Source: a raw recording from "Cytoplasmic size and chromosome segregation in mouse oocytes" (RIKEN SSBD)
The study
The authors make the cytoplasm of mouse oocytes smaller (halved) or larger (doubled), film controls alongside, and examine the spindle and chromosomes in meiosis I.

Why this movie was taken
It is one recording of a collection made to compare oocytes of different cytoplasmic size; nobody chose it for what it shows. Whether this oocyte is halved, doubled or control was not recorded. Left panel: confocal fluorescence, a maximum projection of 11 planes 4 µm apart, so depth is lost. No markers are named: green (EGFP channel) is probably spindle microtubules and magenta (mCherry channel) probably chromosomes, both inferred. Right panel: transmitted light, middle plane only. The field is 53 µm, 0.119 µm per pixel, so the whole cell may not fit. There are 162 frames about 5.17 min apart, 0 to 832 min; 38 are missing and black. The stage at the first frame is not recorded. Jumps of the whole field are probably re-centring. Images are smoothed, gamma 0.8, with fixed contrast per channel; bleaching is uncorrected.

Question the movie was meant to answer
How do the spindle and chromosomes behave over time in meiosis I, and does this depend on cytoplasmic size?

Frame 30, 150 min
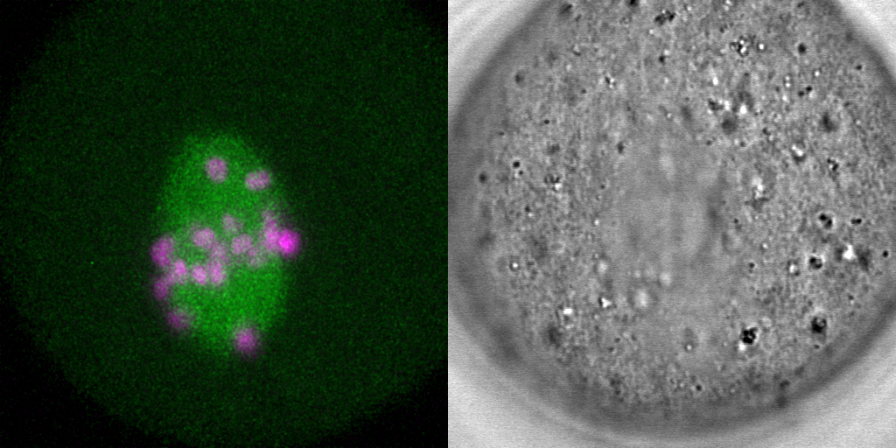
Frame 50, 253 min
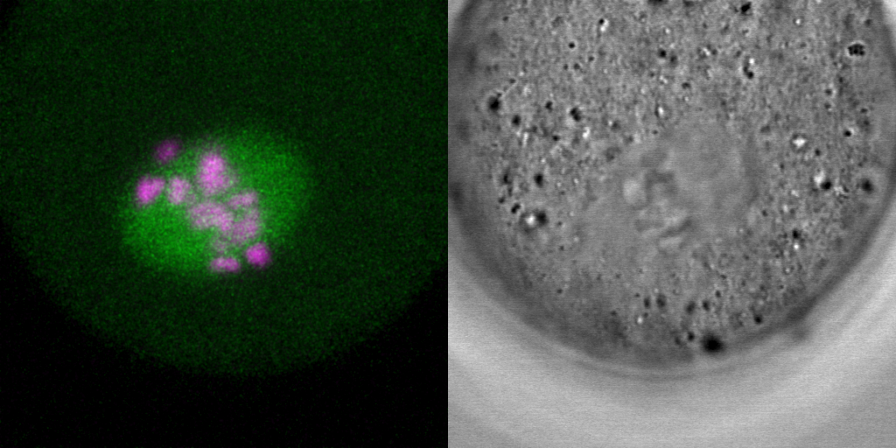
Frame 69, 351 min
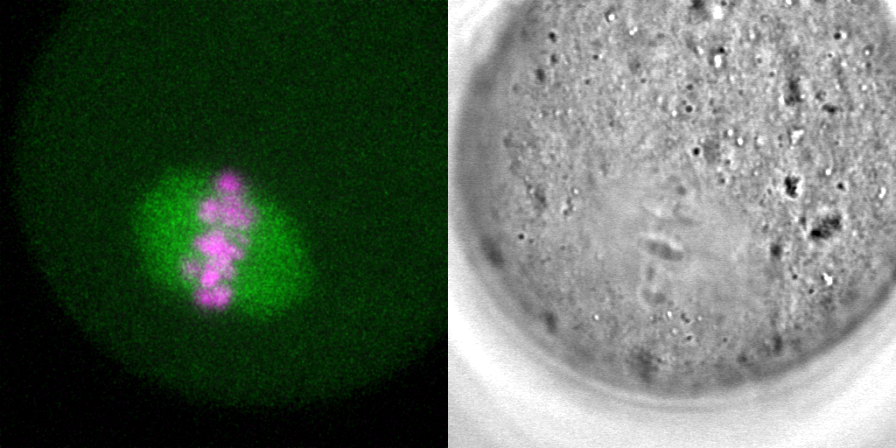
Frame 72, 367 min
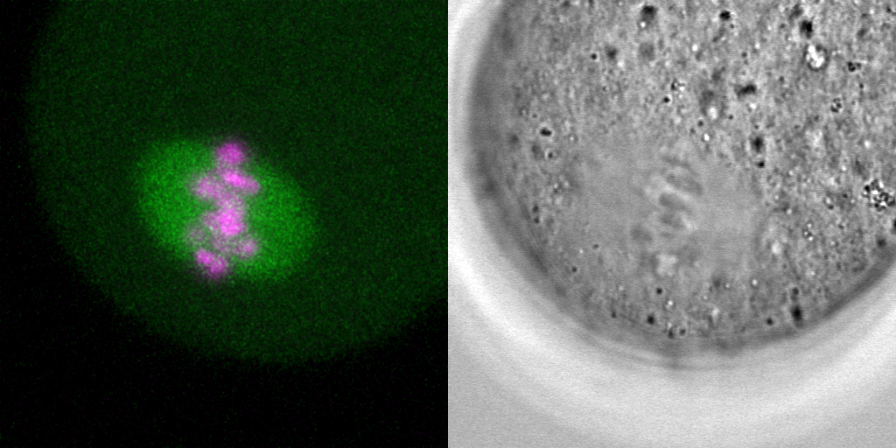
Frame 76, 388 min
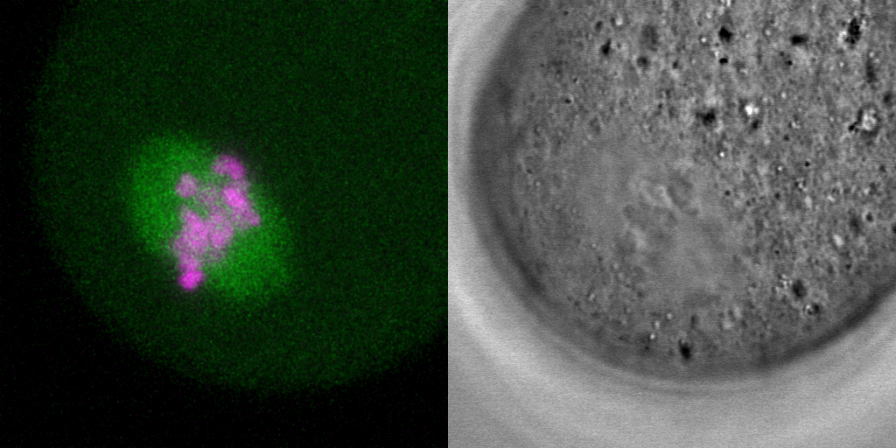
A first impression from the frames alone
Rim sharpness suggests a hidden depth shift: the 'central' spindles may lie near the upper or lower cortex. Seen: the oocyte edge is a thin crisp line at 0-67 min. It is a broad, dark, blurred band in most frames from 119 to 475 min, crisp again at 491-537 min, and blurred again at 641-760 min. The blurred periods include those when the spindle looks 19-24 µm from any visible cortex (about 98-186 min and 703-734 min). Inference: if re-centring also follows chromatin in depth, a blurred rim means the middle plane has left the oocyte's equator, so the spindle has moved toward the top or bottom. Vertical migration in meiosis I could then begin by about 2 h instead of 186 min, and the apparently deep metaphase II spindle could be cortical. This affects every migration statement in the notes.

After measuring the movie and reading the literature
A blurred egg outline can hide spindle depth
When the egg's outline goes blurry in this film, the microscope has probably followed the chromosomes up or down away from the egg's widest level, so a spindle that looks deep in the flat picture may be nearer the egg surface, but how near and from when cannot be fixed from these images.

Where a spindle sits in an oocyte matters because an off-centre division makes a small polar body. This film shows spindle position only as a flat projection, so movement in depth is hidden. The test that would settle it, fitting a sphere to all 11 planes, cannot be run here, and the substitute does not fix a distance or onset in meiosis I.

What is seen is clear. The rim is sharp for 47 min, blurs by 57-78 min, sharpens during polar-body extrusion and blurs again. Granules remain sharp. They end more than 2 um inside the projected radius in 79 of 90 fitted soft-rim frames and in none of 10 sharp-rim frames. The chromatin site is a granule-free clearing in all nine periods tested, so the transmitted plane contains the spindle. Together these suggest that the microscope follows chromatin above or below the equator. Depth tracking is inferred; a closely matching protocol uses autofocus macros with the same stack.

Support is best after the first division. In L16, one oocyte, chromosomes tethered to the polar body come to the projected centre as the rim blurs. There the cutoff follows lateral position with slope 0.78-1.01, near the 1 expected of a sphere, in all four variants. In this movie the slope is 0.74-0.96, and one of four intervals includes zero. The apparently deep spindle at 703-734 min was thus probably nearer the cortex than 19-20 um, perhaps 9-17 um. At 832 min, in a crisp frame, it lies 11 um from the margin.

Several measurements go the other way. In L16 before extrusion 13 of 14 soft-rim frames show no granule loss, and the rim softens as the spindle lies further out (rho -0.63); a soft rim alone is therefore not proof, although granule contrast is weak there. In this movie, over frames 12-95, lateral position and cutoff are unrelated (rho 0.01). In frames 68-93 the slope is zero. A 3 um bias would cut early off-centre distance from 16.2 to 10.1 um, close to the initial 9.2. Uncorrected depth near 475 min is implausibly large.

Could projection cause it? Yes, for apparent central position: that is the finding itself. It cannot cause the rim blur, which is in the single transmitted plane; dark-rim shading could exaggerate depth.

L27 also loses rim sharpness with its depth untested; L8 does not. PMC8077531 already measures only in-plane spindles. What is left is a caution for this archive: 2D migration claims need the raw stacks.

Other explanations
Rim blur from optics or surroundings without a depth shift: about 15-20% overall. For: L16 before extrusion, 13 of 14 soft-rim frames without cutoff loss. Against: 79/90 frames here do have it.

Cutoff shortened by the dark rim band, so depth exaggerated: about 50% for a material effect in meiosis I. For: D near the starting value with 3 um bias; frame 90-95 jump. Against: cutoff follows lateral position after extrusion, clearly in L16.

Focus drift with the spindle left at the equator: about 7%. Against: clearing and bivalent relief in the transmitted plane.

Tracker catch-up at frames 10-16 (chromatin already off-plane): about 30% for the early timing. For: rapid change; weaker clearing in frames 1-11 (0.64-0.68) than later. Against: chromosome relief within the contours at frames 7-10.

Rolling of the oocyte: likely contributor (about 60%) to later exchange of lateral and vertical position, especially L16 after extrusion; not separately tracked, so untested here.

Whole-image defocus: about 3%; granules are sharp. Flattening: about 5%; radius nearly constant and circle residual 0.2-0.3 um in most frames.

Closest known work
Nearest is PMC8077531 (opened, passages): spindle-cortex distance measured only for spindles parallel to the observation plane; MII spindles off-centre in about 97% of oocytes; slightly off-centre spindle assembly before migration cited. Same: knows 2D cannot measure out-of-plane spindles, and expects off-centre MII spindles. Differs: excludes them instead of inferring depth.

PMC7253481 (opened, passages): matching acquisition, 11 sections every 4 um with autofocus macros, shown as projections. Differs: no rim-focus depth inference in the passages read.

PMC6168559 (opened, passages): spindle-to-cortex distances and post-anaphase-onset migration; no such depth test in the passages read.

PMC8448345 (not opened, abstract only): MII spindle kept close and parallel to the cortex.

Left as new: only a practical cue, granule cutoff with rim blur, for spotting off-equator spindles in this archive.

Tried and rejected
Transmitted outline against fluorescent radius, the first reader's quick test: little power, since the projection keeps the equator while the offset is below about 20 um and the outer outline barely moves.

Circular-shift nulls: not relied on. Frames are serially correlated, and L16 before extrusion passes with the same sign despite an opposite rim trend. Replaced with block bootstrap and four analysis variants. A ray sector facing away from chromatin could not be run (n 0, outside the field).

L8 and L16-before cutoffs: low granule contrast, and L8 cutoff lies 2-3 um beyond its fluorescent radius, so L8 is a control for rim sharpness only. L27: rim gradient measured, sphere fit not attempted because of its non-spherical fused-cell outline. Extrusion frames 96-118 could not be circle-fitted in this movie.

My first version's claim that meiosis I drift after 3 h is largely rolling at constant distance: withdrawn as unstable.

